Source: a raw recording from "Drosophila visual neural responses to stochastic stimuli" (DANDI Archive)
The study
The authors image neurons of the motion-detection circuit in the optic lobe of living fruit flies by two-photon microscopy during visual stimulation. They alter ion channel expression in single cell types to ask how the timing of inputs sets the speed tuning of motion detection. Direction-selective T4 cells receive excitation from Mi1 and Tm3 and inhibition from Mi4 and CT1.

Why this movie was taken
It is one of many recordings of Tm3 neurons in control and manipulated flies. This female carries RNAi against the calcium channel cacophony in Mi1, another cell type. Tm3 expresses GCaMP6f (brighter when calcium rises; 930 nm excitation). There is one fluorescence panel. The clip is a 59.69 s excerpt (raw frames 363-1142 of 11577), four raw frames averaged per frame, about 0.31 s apart at the stated 13 Hz (the series header says 3 Hz, taken to be an error). The stimulus during the clip and the scale are not recorded. Stripes or uniform flicker are probably stray stimulus light. Frames appear already motion-corrected, so black margins and jumps can occur; four raw frames were also moved back. Smoothed 1 px, fixed contrast, enlarged 2x; may be rotated or mirrored. Bleaching was not corrected. No structure is labelled.

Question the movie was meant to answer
How does Tm3 calcium fluorescence vary over time and across the field in a visually stimulated fly with this Mi1 manipulation?

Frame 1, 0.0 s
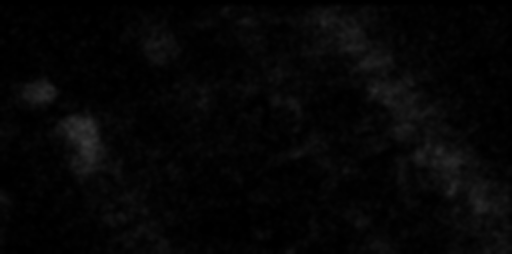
Tm3 neurons carry brightness signals through the fly's optic lobe. In earlier work, photoreceptors drive the lamina cell L1, whose glutamate inhibits its targets. When light increases, L1 releases less, so Tm3 depolarizes and calcium rises in its processes [PMC6845231]. Tm3 cells repeat across the medulla, one part of visual space after another, but each spreads over several columns and its processes in layer M10 match no single column [PMC5435463]; "column" here therefore means a small neighbourhood of Tm3 processes. Their terminals in M10 excite T4 dendrites alongside Mi1. They also send axons to the lobula. In this fly, RNAi targets cacophony, the presynaptic calcium channel that triggers transmitter release, in Mi1 but not in Tm3. Any change in Tm3 would therefore be indirect, for example through Mi1's contacts onto Tm3 or circuit feedback. One fly without a control cannot show that effect.

At the start, the Tm3 processes show little GCaMP6f fluorescence, consistent with low calcium, though weak expression or a dim focal plane would look the same. A faint, patchy oblique band is probably one medulla layer where neighbouring Tm3 arbors line up. Two compact patches lie across the dark gap, the lower one clearly brighter than the band; they could be terminals in another layer or the lobula, or cell bodies. Whether their brightness reflects activity or indicator content needs later frames.

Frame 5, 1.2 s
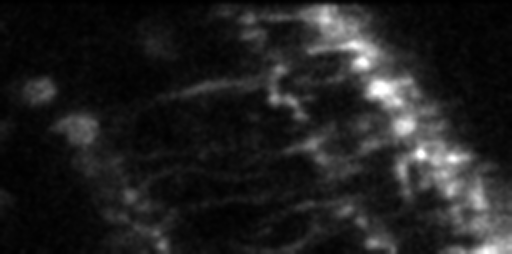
Tm3 calcium probably rises sharply across many neighbouring cells. After staying dim through 0.6 s, their arbors and connecting neurites light up together by 0.9 s, and the proximal layer gains more by 1.2 s, to about ten times its starting level. A shared ON input would fit: less glutamate from L1 would depolarize many columns at once and open their calcium channels. With 0.31 s sampling, no spread between columns can be resolved, and the stimulus is unknown. In another fly (Tm3 with NaChBac), recorded over the same stretch of its session, Tm3 also lights up across the field within the first second, which favours a visual trigger.

The lit anatomy fits Tm3: a beaded distal layer, thin neurites crossing the medulla, an intermediate layer of small arbors, and dense proximal arbors, probably M1, M5 and M8–M10. The two compact patches beside the distal layer are therefore more likely cell bodies than terminals. They brighten two- to threefold, far less than the arbors, which argues against a general gain or laser change and fits calcium entry mainly in the processes. However, the lower patch changes shape just as the fine neurites appear, so a focal shift could contribute.

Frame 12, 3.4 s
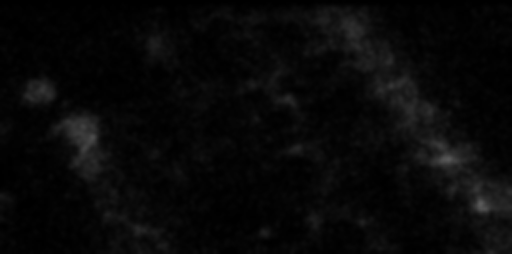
Tm3 calcium falls back in two steps. Fluorescence in the proximal arbors drops steeply from 1.2 to 2.1 s, levels off at about a fifth to a quarter of its rise until 2.5–2.8 s, then falls again, leaving a faint band by 3.4 s. In other neurons GCaMP6f decays within a few hundred milliseconds, so the pause is probably too long to be sensor decay alone. Weaker calcium entry may have continued until input fell. In another fly (Tm3 with NaChBac), recorded over the same stretch of its session, Tm3 also stays elevated until about 2.2 s before falling, so a longer-lasting visual input is a likely reason. With less depolarization, channels close and pumps clear the calcium. If the light dimmed, L1 would release more glutamate and inhibit Tm3, but the stimulus is unknown.

The cell bodies dim less, by about a half, again arguing against a general gain change. However, the focal plane also shifted: the lower cell-body patch lengthens as the thin neurites vanish, small spots appear among them, and the intermediate arbors take a different shape. That strengthens the earlier focus caveat, so part of the fall may be movement.

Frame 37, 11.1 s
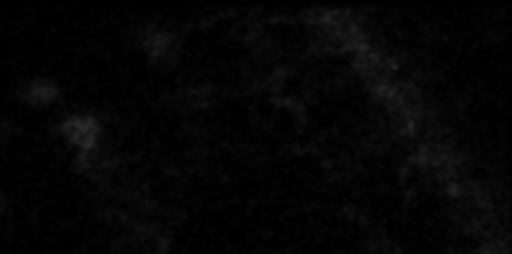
Tm3 calcium completes its fall by about 4.6 s and then stays low, with no clear event through 11.1 s. The last bright knots in the proximal arbors are almost gone by 4.6 s, leaving a faint, patchy layer. Little calcium probably now enters through voltage-gated channels, while pumps and exchangers hold it near rest. No column or group of columns flashes above the frame-to-frame flicker of under a tenth, so this population shows no obvious spontaneous activity. Darkness or steady light could both explain the quiet, since Tm3 responds mainly to brightness changes in earlier work. GCaMP6f is also insensitive at low calcium, so small fluctuations or deeper inhibition could be hidden.

Both cell bodies go on dimming slowly after the arbors have settled, losing a further fifth to a quarter between 4.6 and 11.1 s, probably because calcium clears more slowly from their larger volume. The lower one stays brighter than the arbors, whereas the upper one falls to about their level. The cell bodies and faint intermediate arbors keep nearly the same positions, so a large, lasting focal shift after 4.6 s is unlikely. The low level therefore serves as a provisional baseline.

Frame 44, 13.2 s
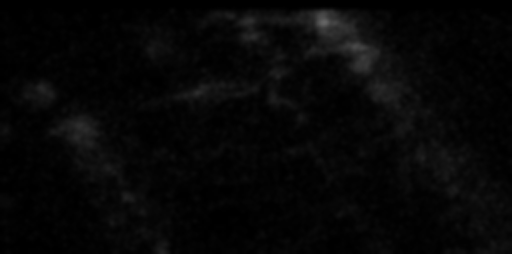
Tm3 calcium probably begins to rise again, this time mainly in a few neighbouring columns. The arbors stay at baseline through 12.9 s. By 13.2 s, the proximal arbors roughly triple in fluorescence at one end of their layer, while those along most of the layer stay dim. A neurite crossing the medulla and small intermediate arbors on the same side light up with them, as expected if depolarization opens calcium channels throughout the same cells. Distal beads beyond the lower cell body also double, so three layers take part. Because Tm3 arbors map visual space, local brightening there could reduce L1's inhibitory glutamate onto just these cells. Alternatively, this may be the uneven start of a wider response. The stimulus is unknown.

Both cell bodies stay within about 15% of their resting level and in place, so a general gain change is excluded and a large focal shift is unlikely to have produced the rise. A small tilt could still add to it, so the reading stays provisional.

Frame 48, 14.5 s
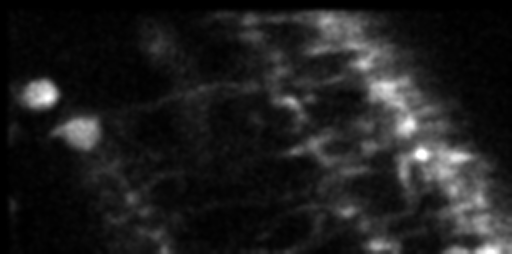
Tm3 fluorescence rises through most of the visible medulla, so the local brightening at 13.2 s was the uneven start of a wider event. The rise passes along the proximal layer in order: the end that lit first reaches half its peak near 13.4 s and the far end near 14.0 s, when the first arbors are already dimming. A moving bright edge could produce this, by relieving neighbouring cells of L1's inhibition in turn and then letting calcium clear. In another fly (Tm3 with NaChBac), recorded over the same stretch of its session, a sweep also crosses the layer within the same second, which favours a visual cause over chance movement.

Some movement may still add to it. At the far end, distal beads and thin neurites appear by 13.5 s, about half a second before the proximal arbors there, too long for signals within single neurons; these beads may instead belong to cells that view other positions. The lower cell body brightens first, by 13.5 s, and the upper one follows by 13.8 s; both then outlast the distal beads. Staggered cell bodies suit neurons activated in turn better than a common refocusing.

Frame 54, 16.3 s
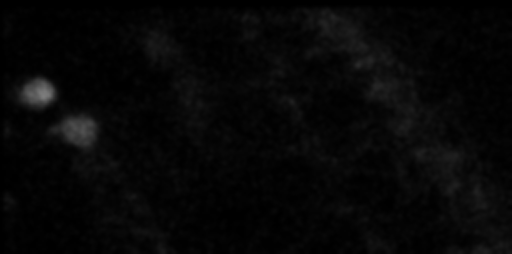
Tm3 calcium falls along the visible layer in much the order in which it rose. The upper arbors, first to light, reach half their peak by about 14.4 s, those midway by about 14.8 s, and the lowest by 15.1–15.2 s. Once falling, each loses roughly half its remaining signal every 0.3–0.6 s, leaving a faint band by 16.3 s without the plateau of the first fall. That pace fits GCaMP6f decay in other neurons, so calcium entry probably dropped abruptly in each group of cells while pumps and exchangers cleared the remainder. A brief response to a passing edge would produce such an ordered fall; a shared loss of light would end activity everywhere at once, which fits less well. The stimulus is unknown.

Movement explains this fall less well than the first. Bright proximal knots and the hooked intermediate arbor fade in place, and the lower cell body keeps its tapered outline. The cell bodies lose little more than half of their signal while the arbors lose nearly all, as expected if calcium clears more slowly from their larger volume, and this argues against a general gain loss. Thus this fall probably reflects calcium.

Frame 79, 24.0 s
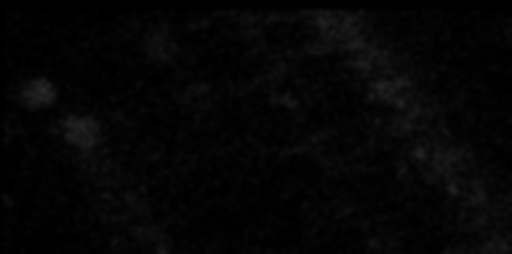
Tm3 cell bodies continue to lose fluorescence long after their arbors have settled, so calcium probably clears much more slowly from the soma. Both cell bodies dim steeply until about 18.8 s and then more slowly, while the proximal arbors stay faint and patchy, with no flash above flicker. This decay takes seconds, longer than GCaMP6f's own decay in other neurons. A soma has little membrane for its volume, so pumps and exchangers probably need longer to remove buffered calcium once entry stops.

The upper cell body starts brighter but fades to about the lower one's level, so the two cells may have differed in calcium load or clearance. Bleaching alone should also dim the arbors noticeably. A slow focal drift away from the cell bodies remains possible, although they stay in place with broadly similar outlines. They now approach the level of the arbors, so most of the brightness they held just after the event was lingering calcium rather than indicator volume.

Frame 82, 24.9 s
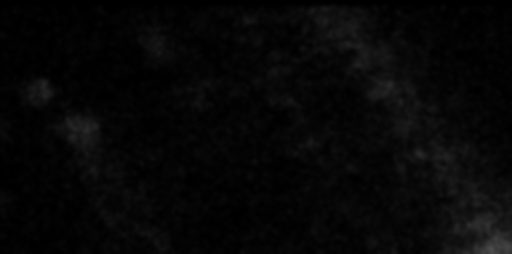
Tm3 calcium probably starts to rise again, so far only in a few columns at one end of the visible proximal layer. After more than 8 s near baseline, the arbors nearest the lower end of the field brighten slightly by 24.6 s and about fourfold by 24.9 s, while the rest of the layer stays near its faint level. This is the opposite end from the one that led at 13.2 s, so the earlier order is not a fixed property of the tissue. A local brightness increase could relieve these cells of L1's glutamatergic inhibition and open their calcium channels, but the stimulus is unknown.

No neurite or intermediate arbor clearly lights up with them, so support for whole-cell depolarization is missing, though those columns are cut by the field edge. Movement may contribute slightly: by 24.9 s the lower cell body gains a faint tail toward the distal band and the upper one dims a little. Changes this small are unlikely to account for a fourfold local rise, but a tilt that brings brighter proximal arbors into focus cannot be excluded.

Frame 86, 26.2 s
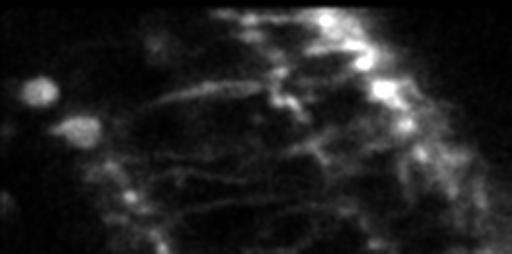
Tm3 calcium rises column after column along the proximal layer. Arbors at the lower end brighten first, those midway by 25.5 s, most upper ones by 25.8 s, and the topmost by 26.2 s, when the lower ones are already dimming; the half-maximum travels the visible stretch in about 0.9 s. The order is opposite to that from 13.2 s, so bright edges moving in opposite directions would fit, each relieving successive columns of L1's inhibition. The stimulus remains unknown.

Intermediate arbors and neurites now light up too, giving the support for depolarization throughout the cells that was missing at 24.9 s. Proximal knots brighten and fade nearly in place, which weakens the tilt explanation, though small movement may add to it. Distal beads low in the field follow about 0.3 s or more behind the lower proximal arbors, perhaps because calcium entry differs there or because they belong to cells that view other positions.

Both cell bodies brighten strongly, the upper one first, whereas in the sweep from 13.2 s the lower one led. The order of the somata therefore reverses with that of the arbors.

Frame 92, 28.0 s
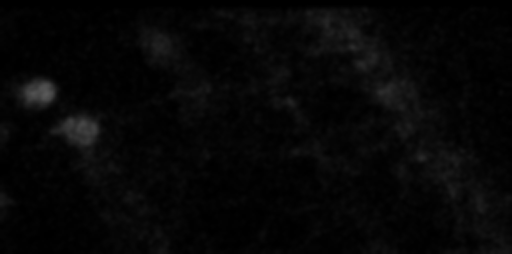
Tm3 calcium falls in all visible columns, with no plateau. The upper proximal arbors, last to light up, drop clearly within 0.3 s and fade to a faint band by 27.4 s, while the lower ones, already dimming at 26.2 s, reach that level somewhat earlier. The fall therefore keeps some of the rise's order, as expected if each column responds briefly when a bright edge passes. It need not mean the light went off: in earlier work Tm3 responses are transient, so excitation can wane under steady light. Calcium channels would then close while pumps and exchangers clear the remainder.

The proximal knots and hooked intermediate arbor fade largely in place, which favours calcium over movement. However, distal beads change pattern by 26.5 s and knots look smeared at 27.4 s, so a small focal shift may add to the loss. The cell bodies dim more slowly and stay brighter than the arbors at 28.0 s, repeating the slow somatic clearance seen after the second event.

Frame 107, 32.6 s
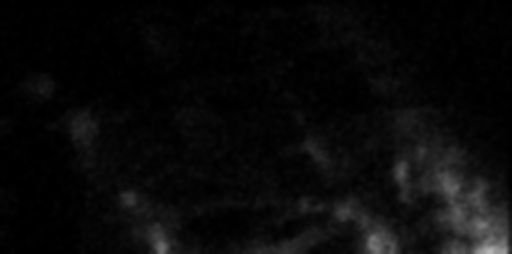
Tm3 calcium rises steeply again, so far only in columns at the lower end. From 28.0 to 32.3 s the arbors stay near baseline while the cell bodies dim slowly, supporting slow somatic clearance. Then, within one 0.31 s frame, distal beads, neurites crossing the medulla, intermediate arbors and proximal arbors light up at that end, as expected if depolarization opens calcium channels along whole cells. This is the end that led at 24.9 s, and the rise is already stronger and spans more layers than that onset did. A bright edge entering the same part of visual space could relieve these columns of L1's inhibition, but the stimulus is unknown.

The upper arbors and the upper cell body look dimmer at this moment, but that says nothing about their calcium: everything above a straight boundary, including empty background, drops to about half, as it would if part of the averaged raw frames had been left black after being moved back. Allowing for this, the upper arbors are still at rest. The same shift of the tissue shows that the brain moved abruptly as the response began, so the first moment of this rise should be read with caution.

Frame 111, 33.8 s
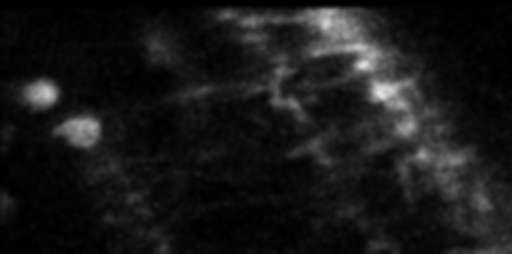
Tm3 calcium again rises column after column from the lower to the upper end of the visible medulla, repeating the order seen from 24.9 s. Lower and middle proximal arbors brighten by 32.9 s, upper ones surge by 33.2 s, and the topmost peak near 33.5 s while the lower ones fade. The half-maximum crosses the layer in about 0.7 s, and the black fill that still halves the upper edge at 32.9 s is too small an effect to create this order. Intermediate arbors and crossing neurites broadly share the sequence, with lower neurites fading before the upper one, as expected if whole columns depolarize in turn. A bright edge moving the same way could relieve each column of L1's inhibition, but the stimulus is unknown. By 33.8 s calcium is falling everywhere as entry wanes.

Both cell bodies brighten, the upper one first again, and dim less than the arbors by 33.8 s, matching slow somatic clearance. The lower one shows its whole, tapered outline once the cut-off top edge of 32.6 s is restored. Lower distal beads lit early this time, so their lag at 26.2 s is not a fixed compartment difference.

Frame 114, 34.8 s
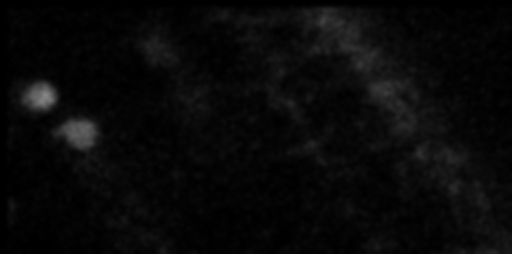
Tm3 calcium falls nearly to baseline in every visible column within about 1 s, again without a plateau. Fluorescence in the proximal arbors drops by about 40% from 33.8 to 34.2 s and by about half again in the next frame. The upper columns, last to peak, stay about two to three times brighter than the lowest until 34.5 s, preserving the activation order. Calcium entry has probably waned while pumps and exchangers clear the remainder, as expected for a brief response to a passing edge. Calcium-triggered transmitter release onto T4 would then probably fall too, though this movie does not measure it.

Movement explains little of this fall: the proximal knots and hooked intermediate arbor fade in place, and both cell bodies keep their outlines. The cell bodies lose roughly 40% of their signal while the arbors lose about 80%, fitting slower somatic clearance and arguing against a general gain loss. Crossing neurites disappear early, perhaps because calcium clears faster in thin processes, but their weak signal would also reach background sooner.

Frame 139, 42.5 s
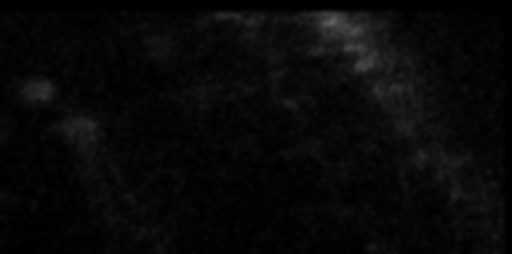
Tm3 calcium probably starts to rise for a fifth time, now in columns at the upper end of the visible medulla. Their proximal arbors stay near baseline until 41.5 s, gain slightly along with the rest of the layer by 42.2 s, and then reach about three times baseline by 42.5 s, along with small arbors nearer the distal side at the upper edge; columns farther down remain faint. The upper end also led at 13.2 s, so a bright edge entering that side of visual space could be relieving these cells of L1's inhibition first, but the stimulus is unknown. Whether activity spreads downward is not yet visible.

Both cell bodies stay level as the upper arbors brighten, so neither the arbors' rise nor their contrast with the lower columns is a general gain change. Before this, the arbors were quiet for several seconds while the somata decayed. The lower soma lost much of its signal by 36.0 s, whereas the upper one faded gradually until about 41 s. Somatic calcium clearance therefore probably differs between cells, though a slight focal shift could also blur and dim the lower one.

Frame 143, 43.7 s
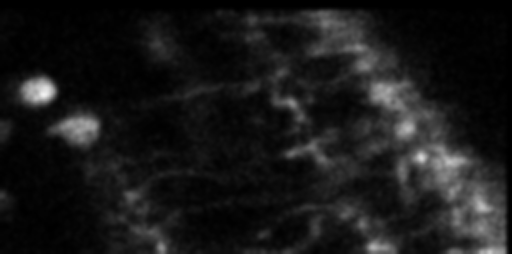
Tm3 calcium sweeps column after column from the upper to the lower end of the visible medulla, resolving the uncertainty at 42.5 s. Upper proximal arbors surge by 42.8 s while the lowest stay dark. Middle ones peak around 43.1 s, and the lowest stay bright at 43.4 s as upper ones fade. The half-maximum crosses the layer in only about 0.4 s, faster than in the earlier sweeps. Intermediate arbors, crossing neurites and distal beads broadly follow this order, as expected if whole columns depolarize in turn. Proximal knots brighten and fade in place, so a tilt explains little here. An edge moving opposite to those behind the previous two events would fit, but the stimulus is unknown.

The lower cell body brightens first this time, as in the sweep from 13.2 s and unlike the two upward ones. The two somata may therefore serve different visual positions rather than differ in response delay, though refocusing could contribute. Both stay bright while the arbors dim, consistent with slow somatic clearance.

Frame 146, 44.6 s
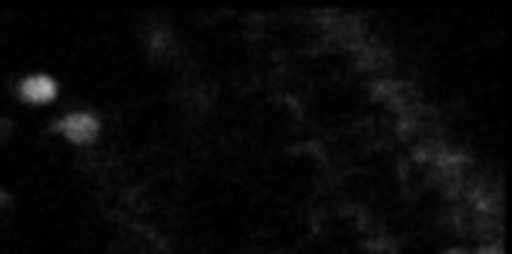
Tm3 calcium falls nearly to baseline in every visible column within about 0.9 s, again without a plateau. Fluorescence in the proximal arbors loses roughly a third to a half with each frame. The middle and lower arbors, later to light up, stay brighter through 44.6 s, a trace of the sweep's order. Calcium entry has probably waned while pumps and exchangers clear the remainder. The decay resembles that after the oppositely ordered sweep at 33.8 s, as expected if Tm3 responds briefly to a passing edge whatever its direction. In earlier work, direction selectivity first appears downstream, in T4.

Proximal knots and the hooked intermediate arbor fade in place, and both cell bodies keep their outlines, so movement explains little. Between 43.7 and 44.6 s the upper soma loses about 30% of its signal and the lower one about 43%, both far less than the arbors. The lower soma also faded sooner after the previous sweep, although it brightened second then, so its clearance is probably faster, not merely earlier.

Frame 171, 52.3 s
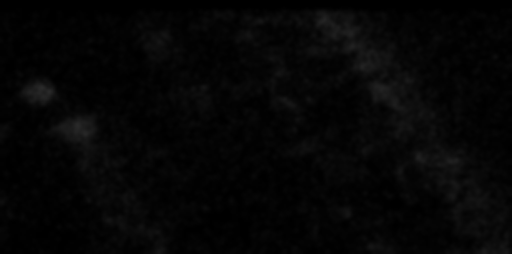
Tm3 cell bodies keep clearing calcium for several seconds after their arbors have gone quiet. The proximal arbors reach a faint baseline by 45.8 s and show nothing above flicker through 52.3 s, so calcium entry there is probably minimal. The upper soma, by contrast, needs roughly 2.5 s to lose about half its remaining signal and levels off only near 51 s. The lower soma drops proportionally more by 45.8 s, with its tapered outline still recognizable, then fades slowly. This supports faster clearance in that cell, though its later blurred edge leaves room for a slight focal shift. Both end similarly dim, as after the second event, so much of their earlier brightness was probably lingering calcium. Bleaching alone should also dim the arbors, which barely change.

Quiet has followed every event, and the gaps between onsets have varied from about 8 to 12 s. In another fly (Tm3 with NaChBac), recorded over the same stretch of its session, Tm3 activity peaks within about a second or so of these same times. Events shared between two brains point to a common visual stimulus rather than an intrinsic rhythm, although what was shown remains unknown.

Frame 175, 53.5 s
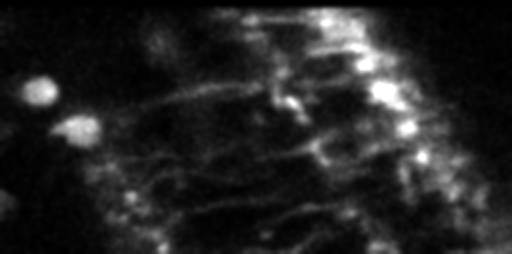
Tm3 calcium rises for a sixth time, again column after column from the upper end of the visible medulla downward. Upper proximal arbors jump from baseline by 52.9 s, those midway brighten by 53.2 s, and lower ones follow by 53.5 s while the topmost have stopped rising. Knots brighten in place, which favours calcium entry over tilt. An edge moving as at 42.5 s could relieve successive columns of L1's inhibition, but the stimulus is unknown.

The lower soma brightens first, as in both earlier downward sweeps and opposite to both upward ones, supporting different visual positions rather than different response delays. Its outline also sharpens, so slight refocusing may add.

Distal beads and crossing neurites farther down light up before the lower proximal arbors, as they did at 13.5 s. Beads lagged in the upward sweep at 26.2 s but led at 32.6 s, and kept pace with the lower arbors at 43.1 s. No fixed delay along the neurites explains this. The beads probably belong to cells viewing other positions, and the edges may not all have moved along one axis, so that sweeps alike along the proximal layer can reach those cells in a different order.

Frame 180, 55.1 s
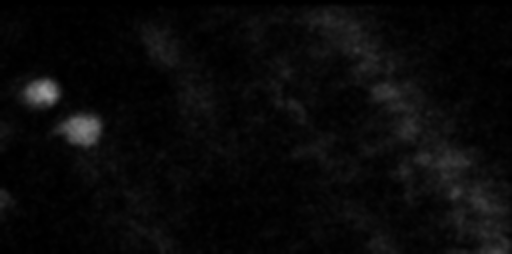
Tm3 calcium completes its downward sweep and then falls nearly to baseline in every visible column by 55.1 s, again without a plateau. The lowest proximal arbors peak at about 53.8 s, when the upper ones are already dimming, and they stay brighter than the upper ones through 54.8 s. The fall thus keeps the order of the rise, with the lowest arbors reaching half their peak about 0.6 s after the topmost, as expected if each column's calcium entry wanes soon after an edge passes, although the stimulus is unknown. Knots and intermediate arbors fade in place, so movement explains little.

Distal beads lower in the field fade while the lower proximal arbors peak. Having also lit earlier, they probably belong to cells that this edge reached sooner, though faster local clearance could contribute.

Both somata lose about half of their signal between 53.8 and 55.1 s while the arbors lose most of theirs, and both keep their outlines, matching slower somatic clearance. Over this interval the two somata fade at about the same rate, so the difference between them seen after the previous two sweeps is not obvious here.

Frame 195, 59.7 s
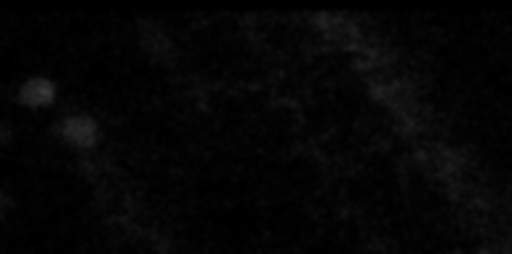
Tm3 arbors return to rest within about a second, while their cell bodies keep clearing calcium for several more. The proximal arbors settle into a faint, patchy band by about 56.0–56.6 s and show no flash above flicker afterward, so little calcium probably still enters. The lower soma loses roughly half its signal by 56.6 s and then fades slowly, whereas the upper one dims more gradually. Both are similarly dim by 59.7 s. Because the lower soma keeps its tapered outline through 58.2 s, focus explains its faster drop poorly, and clearance is probably somewhat faster in that cell, as after the earlier sweeps.

Across the clip, Tm3 produced six brief calcium events separated by quiet, the last five as column-by-column sweeps in one order or the other. Another fly (Tm3 with NaChBac), recorded over the same stretch of its session, is active at nearly the same times, so a shared visual stimulus almost certainly drives them. Edges crossing visual space in different directions would fit, but the stimulus record is missing, and without a control fly shown the same stimulus the effect of Mi1 cacophony knockdown cannot be established.

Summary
Tm3 neurons carry brightness-increase signals across the medulla to T4. In earlier work, L1's glutamate inhibits Tm3, and brightening relieves this so that calcium enters. Here GCaMP6f reported six brief calcium events, starting near 0.9, 13.2, 24.6, 32.6, 42.5 and 52.9 s, with the arbors near baseline between them. The first lit many columns together, within the sampling limit, and fell in two steps until about 4.6 s. The other five swept along the proximal layer in about 0.4–0.9 s: the second, fifth and sixth from the upper end to the lower, the third and fourth the opposite way. Falls kept the order of the rises. Neurites and intermediate arbors broadly joined in, as expected if whole cells depolarize. Arbors usually returned close to baseline within one to two seconds, while cell bodies dimmed over several seconds. Another fly (NaChBac in Tm3), recorded over the same raw frames, was active at nearly the same times, so the events are very probably visual. Passing bright edges would explain the sweeps, but this is a guess because the stimulus is unrecorded.

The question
Partly. Tm3 fluorescence varied as brief events about 8–12 s apart, each followed by quiet, as the dim frames at 0.0, 28.0 and 59.7 s and the bright ones at 14.5 and 43.7 s show. Across the field, columns brightened in sequence: from the upper end at 13.2–14.5, 42.5–43.4 and 52.9–53.8 s, and from the lower end at 24.6–26.2 and 32.6–33.5 s. Proximal arbors changed fast, with decay constants of about 0.5–0.9 s, and cell bodies slowly, about 1.2–2.4 s. The movie cannot name the stimulus or show what Mi1 cacophony knockdown does, since no control fly here saw the same stimulus over the same stretch. A focal shift blurs the first event, and partly black frames hide the upper field at 32.6–32.9 s.

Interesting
First, the sweeps ran in both orders, and the cell bodies reversed with them: the upper one led in upward sweeps, the lower one in downward sweeps. The lower distal beads, however, led, lagged or kept pace in ways that the upward or downward order alone does not predict. Edges moving along more than one axis, reaching cells that view different positions, could explain this. I am confident of the arbor order, less so of the axes. Mapping each soma's and bead's receptive field with edges in several directions would test it.

Second, somatic calcium outlasted arbor calcium by seconds, and the lower soma faded faster than the upper after each of the five sweeps. Low surface-to-volume ratio and different buffering or extrusion could explain this. The slow decay is likely; the difference between cells is less certain. Volumetric imaging with a calcium-insensitive reference dye would exclude focus and compare clearance.

Third, the first event lit columns together and paused at an intermediate level until about 2.8 s, unlike later ones. The second fly also lit up together and stayed elevated for about two seconds, so a full-field or longer-lasting input is plausible, although the focal plane here did shift during the pause. Full-field flashes and edges of varied duration, imaged faster, would test it.

